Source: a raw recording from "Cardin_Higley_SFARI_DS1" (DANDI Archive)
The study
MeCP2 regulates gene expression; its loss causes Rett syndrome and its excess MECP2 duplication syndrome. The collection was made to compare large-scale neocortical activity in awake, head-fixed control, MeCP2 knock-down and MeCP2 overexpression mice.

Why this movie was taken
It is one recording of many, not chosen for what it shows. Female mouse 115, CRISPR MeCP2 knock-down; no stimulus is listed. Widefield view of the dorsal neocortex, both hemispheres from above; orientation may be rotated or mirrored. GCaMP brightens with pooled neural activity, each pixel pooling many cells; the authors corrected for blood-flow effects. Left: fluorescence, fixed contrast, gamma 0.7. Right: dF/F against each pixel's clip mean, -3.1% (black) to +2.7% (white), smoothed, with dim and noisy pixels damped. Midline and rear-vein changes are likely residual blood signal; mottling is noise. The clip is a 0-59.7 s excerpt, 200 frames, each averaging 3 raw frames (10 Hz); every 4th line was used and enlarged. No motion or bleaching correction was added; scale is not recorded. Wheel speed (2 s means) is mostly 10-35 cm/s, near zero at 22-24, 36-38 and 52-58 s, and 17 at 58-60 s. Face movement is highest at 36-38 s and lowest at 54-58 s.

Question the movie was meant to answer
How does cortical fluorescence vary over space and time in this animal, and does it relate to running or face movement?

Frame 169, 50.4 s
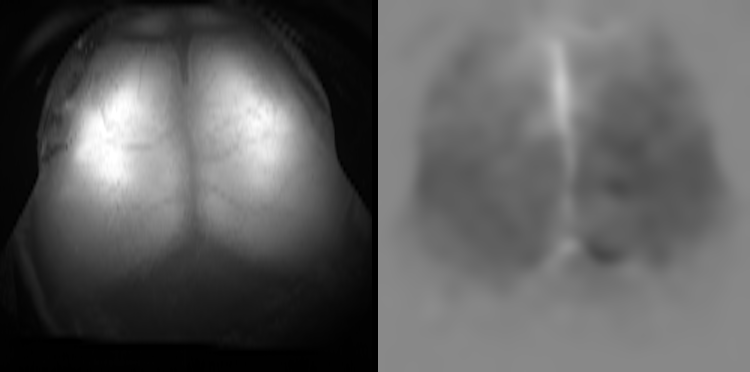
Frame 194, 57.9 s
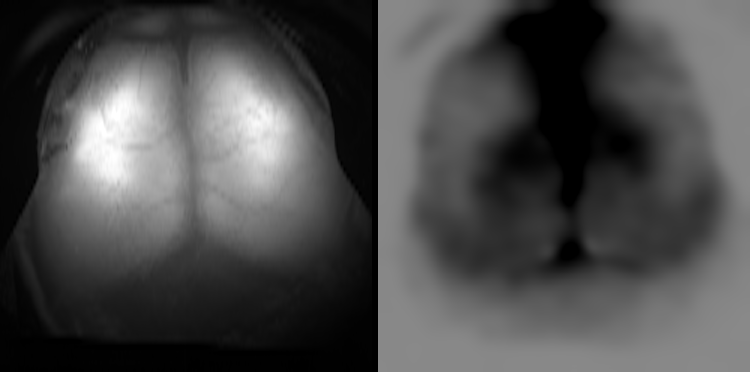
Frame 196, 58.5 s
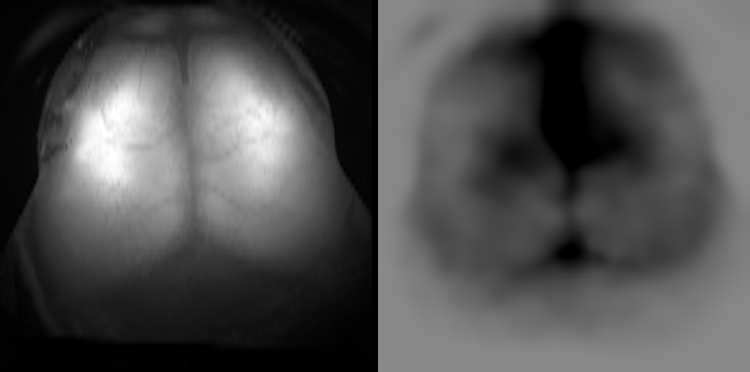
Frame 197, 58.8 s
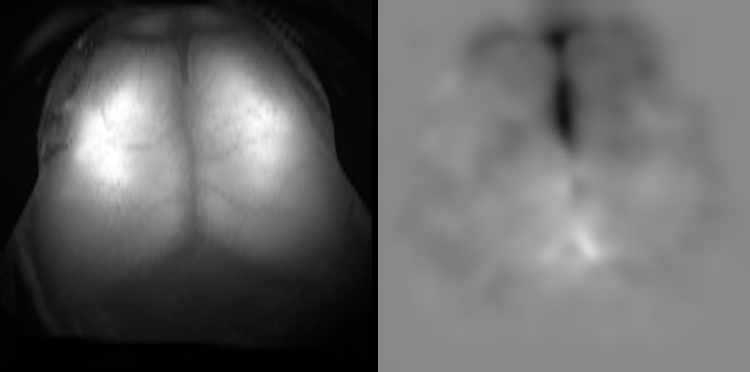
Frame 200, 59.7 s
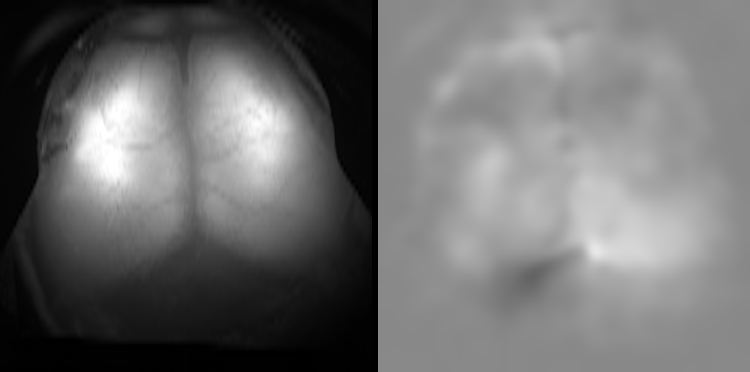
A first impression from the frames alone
A bounded paired deficit is held for about six seconds of stillness and mostly lost in one frame. Seen: both hemispheres hold a wing-shaped deficit from 52.8 to 58.5 s. Its outline is similar to that in the first pause (23.7-24.3 s), and lateral frontal cortex stays near average at 56.1 s. Most of it is gone at 58.8 s. It persists while the confluence nearly recovers. Established: locomotion drives limb somatosensory cortex in other mice, and more blood normally dims fluorescence. Inference: this could be the withdrawal of tonic limb and motor drive during combined body and face stillness, with running setting the clip baseline. The slow hold with a fast release does not look like a simple blood-volume time course.

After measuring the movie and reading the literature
Limb area dims when the mouse stops running
When this mouse stops running and keeps its face still, a matching patch on each side of its cortex, probably the limb area, dims by about 2% until movement resumes; the patch was relatively dimmer than during running in all 14 pauses measured in five mice, controls included, so this looks like the ordinary difference between rest and running.

What cannot be tested here comes first: no violet channel, GFP mouse, atlas registration or behaviour finer than 2 s is available, so neural origin and area identity are inferred. What is seen is a rest-running difference.

As the wheel slows after 52 s, two wing-shaped regions flanking the midline fall 2-3% below the clip mean and stay low until 58.5 s. The 22-24 s pause gives the same map (off-midline r=0.93 against a 99th percentile of 0.57 for running windows). Motion, duplicated frames and display clipping do not explain it. Nor does the clip-mean baseline: against running alone the wing is -2.6%, posterior cortex -1.6% and lateral frontal cortex -0.65%.

Two parts of the description need correcting. The deficit is strongest in the pair, not confined to it. And its abrupt loss is a brain-wide step, in both releases of this clip; at 58.8 s the wing loses 85% of its deficit and the remaining off-midline cortex 90%. Three-frame averaging also limits how abrupt it can be shown to be. The release cannot argue for a neural wing signal.

The pattern is not special to this animal or to knock-down. Across five mice with running, two of them controls, wing contrast is below its running mean in 14 of 14 pauses on both references. The stricter test, below every running bin, holds in 13 of 14 with the lateral reference and 10 of 14 with the posterior one. Mouse 114 is the weakest. Map shape repeats without hand-placed ROIs, r=0.61-0.97. The still-throughout session cannot test it.

Several measurements limit the interpretation. Face movement outweighs moving in 4 of 5 movies for the lateral reference, but mostly not for the posterior reference. At 36-38 s, low speed with high face movement lacks the deficit, but the brightness is general and fades within the bin; in control 104 moderate face movement at zero speed does not lift the contrast. Within running, speed has no consistent effect.

Blood is the main rival. The movie keeps vein signals and pial branches; GFP-only mice brighten at running onset; midline veins lose haemoglobin then. Given the sinus signal, movement keeps a partial correlation of 0.37-0.65 in three mice but only 0.11-0.13 in two. Against it, limb cortex gains blood in locomotion, which should dim it. I put a mainly neural cause at 70% and a mainly vascular one at 25%.

Limb areas are already the best guide to run versus rest in cortex-wide calcium imaging. No source paper was found. This is real, ordinary, and of low novelty.

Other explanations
(a) Mainly haemodynamic: about 25%. FOR: wing contrast correlates with the sagittal-sinus signal (frame r=0.61-0.89); partial correlations nearly vanish in 2 of 5 mice; GFP-only mice brighten at running onset, about 1% in two-photon V1 and similar in widefield; large midline veins lose haemoglobin at locomotion onset, consistent with a midline brighter in running. AGAINST: expected sign in limb cortex is opposite, and the deficit is area-shaped. Movement drives both signals, so the regression cannot separate them. 
(b) General arousal/face-movement change, strongest in these areas: not exclusive of the favoured reading and not separable here; supported by brain-wide releases (2 of 2) and face coefficients. 
(c) Motion, duplicate-frame or display artefact: under 3%. 
(d) Specific to MeCP2 knock-down: under 5%, as both control mice show it (7 of 7 pauses); whether its size differs by genotype was not tested.

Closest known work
Nearest: PMC10986998 (opened in passages): head-fixed mice, cortex-wide one-photon calcium imaging; anterior forelimb and hindlimb somatosensory areas contribute most to classifying run vs rest. Same: limb areas distinguish run from rest. Different: a decoder, not a map of single pauses; it also reports only weak positive correlation with state in all areas (0.21). What is left as new: at most the time course of single pauses, which is not enough for a claim. 
PMC8802326 (opened in passages): Fig 2 caption says it shows locomotion-related blood volume in forelimb/hindlimb and frontal cortex and neural activity in both; blood and electrophysiology, not GCaMP. 
PMC12119086 (opened in passages): GFP-only brightening at locomotion onset, V1 and ACC; passages read do not test limb-cortex pauses. 
PMC11931294 (opened in passages): early haemoglobin fall in large veins from the sagittal sinus at locomotion onset. 
PMC11136495 (opened in passages): two-photon; neurons tied to arousal/movement concentrate in M1 and limb somatosensory areas in an example session, though mean walk-speed correlation was not significant in any area. 
PMC10278990 (search abstract only): somatosensory neuronal calcium increases in locomotion.

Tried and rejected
Motion: rejected; the first phase-correlation estimate returned almost only zeros, so it was replaced. Duplicate frames: none. Display clipping in cortex: rejected. Release specific to the limb area: rejected. Genotype-specific: rejected. Simple dependence on running speed: not supported; within-running r is -0.27, 0.33, 0.57 and 0.03 in 115, 114, 113 and 103, with too few bins in 104. Separating neural from blood signal by the sinus: inconclusive. Hand-placed ROIs: placed after seeing the maps, so an ROI-free split-half test was added; maps repeat at r=0.90, 0.97, 0.61, 0.92, 0.96, and the darkest 20% from one half stays darker in the other in 5 of 5 movies. The split-half includes posterior cortex and does not by itself prove a limb outline. 
Raw-data processing: the excerpt's clip-mean baseline sets where zero lies, but not the contrast between periods; a running-only baseline keeps it. Averaging 3 raw frames limits 'one frame' to a change within a few tenths of a second and hides the 10 Hz time course. Every-4th-line sampling and smoothing blur borders but cannot create state-locked pairs (inference).

